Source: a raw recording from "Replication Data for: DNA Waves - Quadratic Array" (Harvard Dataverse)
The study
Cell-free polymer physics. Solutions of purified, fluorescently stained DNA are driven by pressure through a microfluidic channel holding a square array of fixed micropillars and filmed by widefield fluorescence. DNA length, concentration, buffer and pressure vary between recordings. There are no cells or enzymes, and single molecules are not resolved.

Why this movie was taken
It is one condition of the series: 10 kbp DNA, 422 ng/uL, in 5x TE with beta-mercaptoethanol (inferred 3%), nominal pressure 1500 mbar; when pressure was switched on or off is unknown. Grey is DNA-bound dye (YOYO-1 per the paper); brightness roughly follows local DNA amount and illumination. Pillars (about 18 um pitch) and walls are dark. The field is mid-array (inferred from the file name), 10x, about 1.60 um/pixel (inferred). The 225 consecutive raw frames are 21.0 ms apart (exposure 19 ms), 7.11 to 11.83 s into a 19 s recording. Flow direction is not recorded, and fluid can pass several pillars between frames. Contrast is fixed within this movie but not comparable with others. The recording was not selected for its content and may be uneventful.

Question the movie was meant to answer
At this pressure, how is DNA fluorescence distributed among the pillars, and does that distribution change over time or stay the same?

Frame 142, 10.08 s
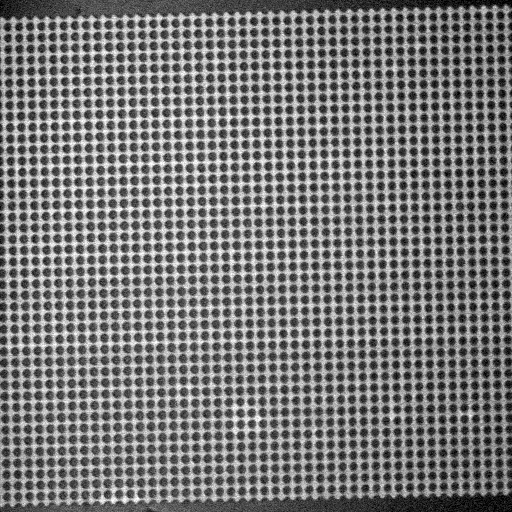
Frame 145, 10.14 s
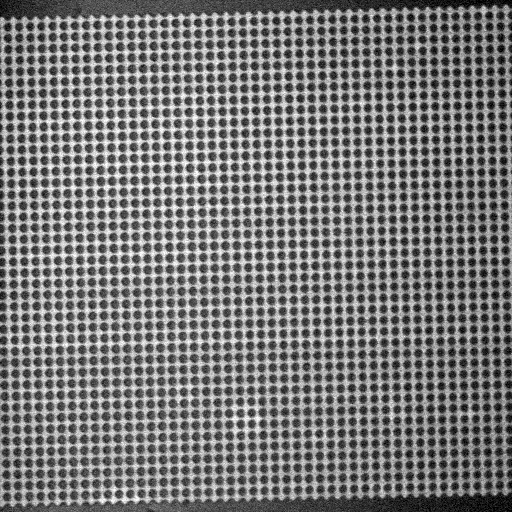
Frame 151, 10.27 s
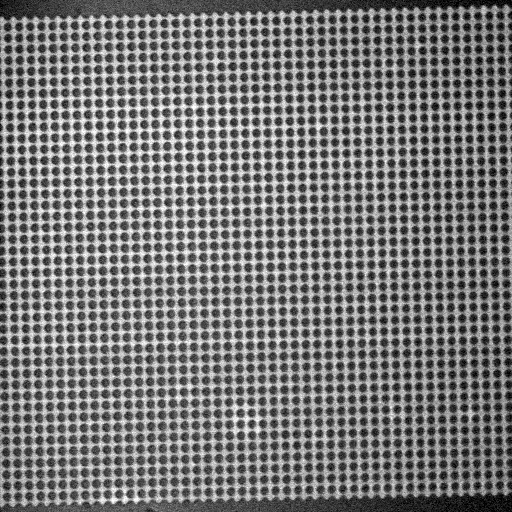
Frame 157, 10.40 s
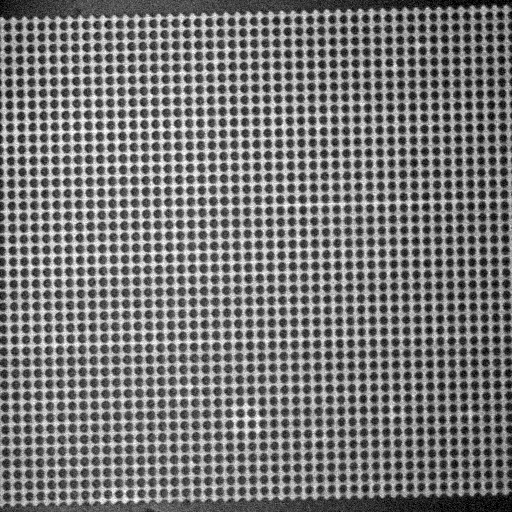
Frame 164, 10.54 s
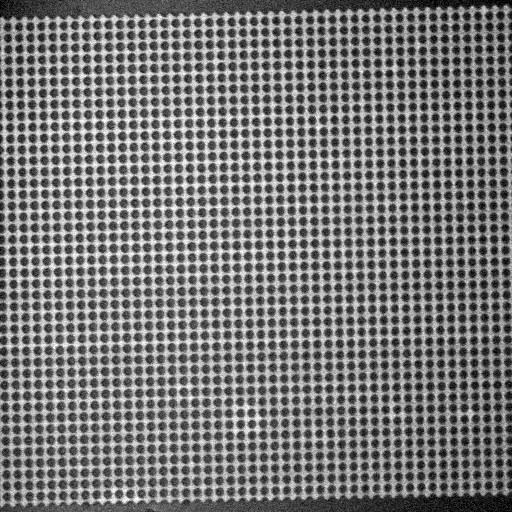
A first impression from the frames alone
DNA-rich lanes arrive, alternate with almost unchanged neighbours, and drain away within about half a second. The earlier lane averages show five lanes gaining 4–7% DNA fluorescence near 10.27 s while the lanes between them stay nearly level. The excess enters from upstream and leaves downstream. It cannot be seen by eye in the contact sheets. Waves are not expected for chains shorter than the row spacing, and a simple wide slug would fill neighbouring lanes together, so the sharp alternation is unexplained. Possible causes (inference): thin threads of poorly mixed or gelled DNA fed into separate streamlines, DNA shed by a mass caught upstream, or elastic sorting upstream. Straight flow with little sideways mixing would keep the pattern sharp.

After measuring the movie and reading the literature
DNA briefly fills the dim flow lanes
In one event lasting about a third of a second, extra DNA swept through five of the eight flow lanes in a strip between pillar rows, the five that are normally dimmer than their neighbours, weakening a standing bright/dim stripe pattern that then returned.

This is one event in one 4.7 s excerpt; the array entrance was not imaged, so its cause is untested.

The DNA flows along about 44 lanes separated by rows of pillars. At 1500 mbar neighbouring lanes differ by several percent in brightness, in a steady pattern. Around frames 140-165 (10.0-10.6 s) something passes through a strip of eight lanes near the upper wall. Lanes 7, 8, 10, 12 and 14 gain 3.5-5.4%; lanes 9 and 13 lose slightly and lane 11 gains under 1%. Quiet windows vary by 0.3%. The excess sits in the gaps, hardly over pillars, and is absent from the control area and walls; image shift is at most 0.02 pixel. The same lanes gain in all four field quarters. The first reader's observation stands, except that lanes 7 and 8 are adjacent and smaller fluctuations begin at about frame 115.

The excess enters at the right and leaves at the left in all five lanes, front at 7-10 mm/s and tail at about 4-6 mm/s. This suits dissolved DNA carried by the flow rather than a local wave, which related work reports absent for such short chains.

Why alternate lanes? All five locally dim lanes of the strip gained, and none of the three locally bright ones gained more than 1.0%. The old pattern's projection fell to near zero, then returned, matching at r = 0.99. Three results temper this. Sliding the gain pattern along the array gives an equally good match in 3 of 68 placements, so the association is only borderline. Lanes 8 and 10 rose above their neighbours, so the stripes weakened (about 3.0 to 1.2% rms) and were not erased. Dim lanes 16 and 18 outside the strip barely changed.

The standing stripes are largely made by flow: in two of two pressure-step movies contrast is about 0.4-0.65% before onset and 1.2-1.8% after. A related paper attributes similar stripes to concentration fluctuations and inlet focusing. The pulse was found in none of four other movies, although the same event, injected as a control, was detected in all eight trials. Two movies show other sudden multi-lane changes, around pressure steps.

I infer a short upstream disturbance feeding DNA-richer fluid into normally poorer lanes (about 50%). Separate threads of poorly mixed DNA remain a serious rival (about 25%), and brightness could reflect alignment or speed. A streak in lane 10 thirty frames earlier is suggestive, but only one of four testable streaks was followed by any change. The source paper could not be read. What is left as new is a single brief refilling of dim lanes.

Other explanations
1. Thin threads of concentrated or gelled DNA fed into separate lanes, unrelated to the stripes (about 25%). For: strip has a net gain (+1.3% full-pitch, lanes 5-16); lanes 8 and 10 overshoot neighbours; the match to dim lanes is borderline by the sliding null. Against: it must hit exactly the five dim lanes by chance (1/56).
2. Change of lane speed, chain alignment or dye brightness rather than DNA amount (about 12%). Not excluded. Against: slow advection across the field.
3. Elastic instability or wave inside the field (about 7%). Against: enters from the right edge; related work reports no waves for DNA shorter than row spacing.
4. Exchange of DNA between neighbouring lanes (about 4%). Against: bright neighbours lose less than 1%, net gain positive.
5. Lamp, stage, focus or pillar change (<2%).

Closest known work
Nearest: PMC10893274 (opened by passages). Same group, quadratic arrays about 8 mm long, 7 µm pillar radius, 4 µm gaps. Same: stripes along flow, put down to concentration fluctuations and inlet focusing. Differs: longer (lambda) DNA; also DNA blobs shed upstream of pillars, with waves. Left as new: one sub-second event in which the locally dim lanes of a strip fill and then return to their earlier levels, in 10 kbp DNA.
PMC10603618 (opened by passages): triangular pillars; instabilities made at the inlet at high flow, with no lateral transport, fading downstream. Differs: geometry, no lane alternation.
PMC5890277 (opened by passages): cooperative clogging of neighbouring pores; analogy only, no DNA.
PMC5430809 (elastic turbulence in entangled DNA; abstract opening only): not lane-based.

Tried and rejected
- Stage, lamp, wall and pillar changes: rejected.
- Projection and averaging: the five lanes gain in each of four separate field quarters, with sub-pixel full-pitch averaging as well as lane centres. Frames are consecutive and raw, so time averaging cannot make it. Excerpting cannot make it but hides whether it recurs. The 'amplitude near zero' value is a projection and overstates the erasure; corrected here.
- Permutation p = 0.0003 ignores spatial structure; the sliding null gives about 0.05.
- Pillar geometry as sole cause of stripes: rejected, contrast depends on flow.
- Streaks as a general trigger: 1 of 4 testable.
- Alternation as a general law: neighbouring lanes change with correlation about 0 to +0.3 in other movies, not opposite.
- First derivative test and one kymograph failed (NaN); redone in a check. The first pulse detector missed lane 14 and was too short in baseline for slow flow; redone with injected controls.

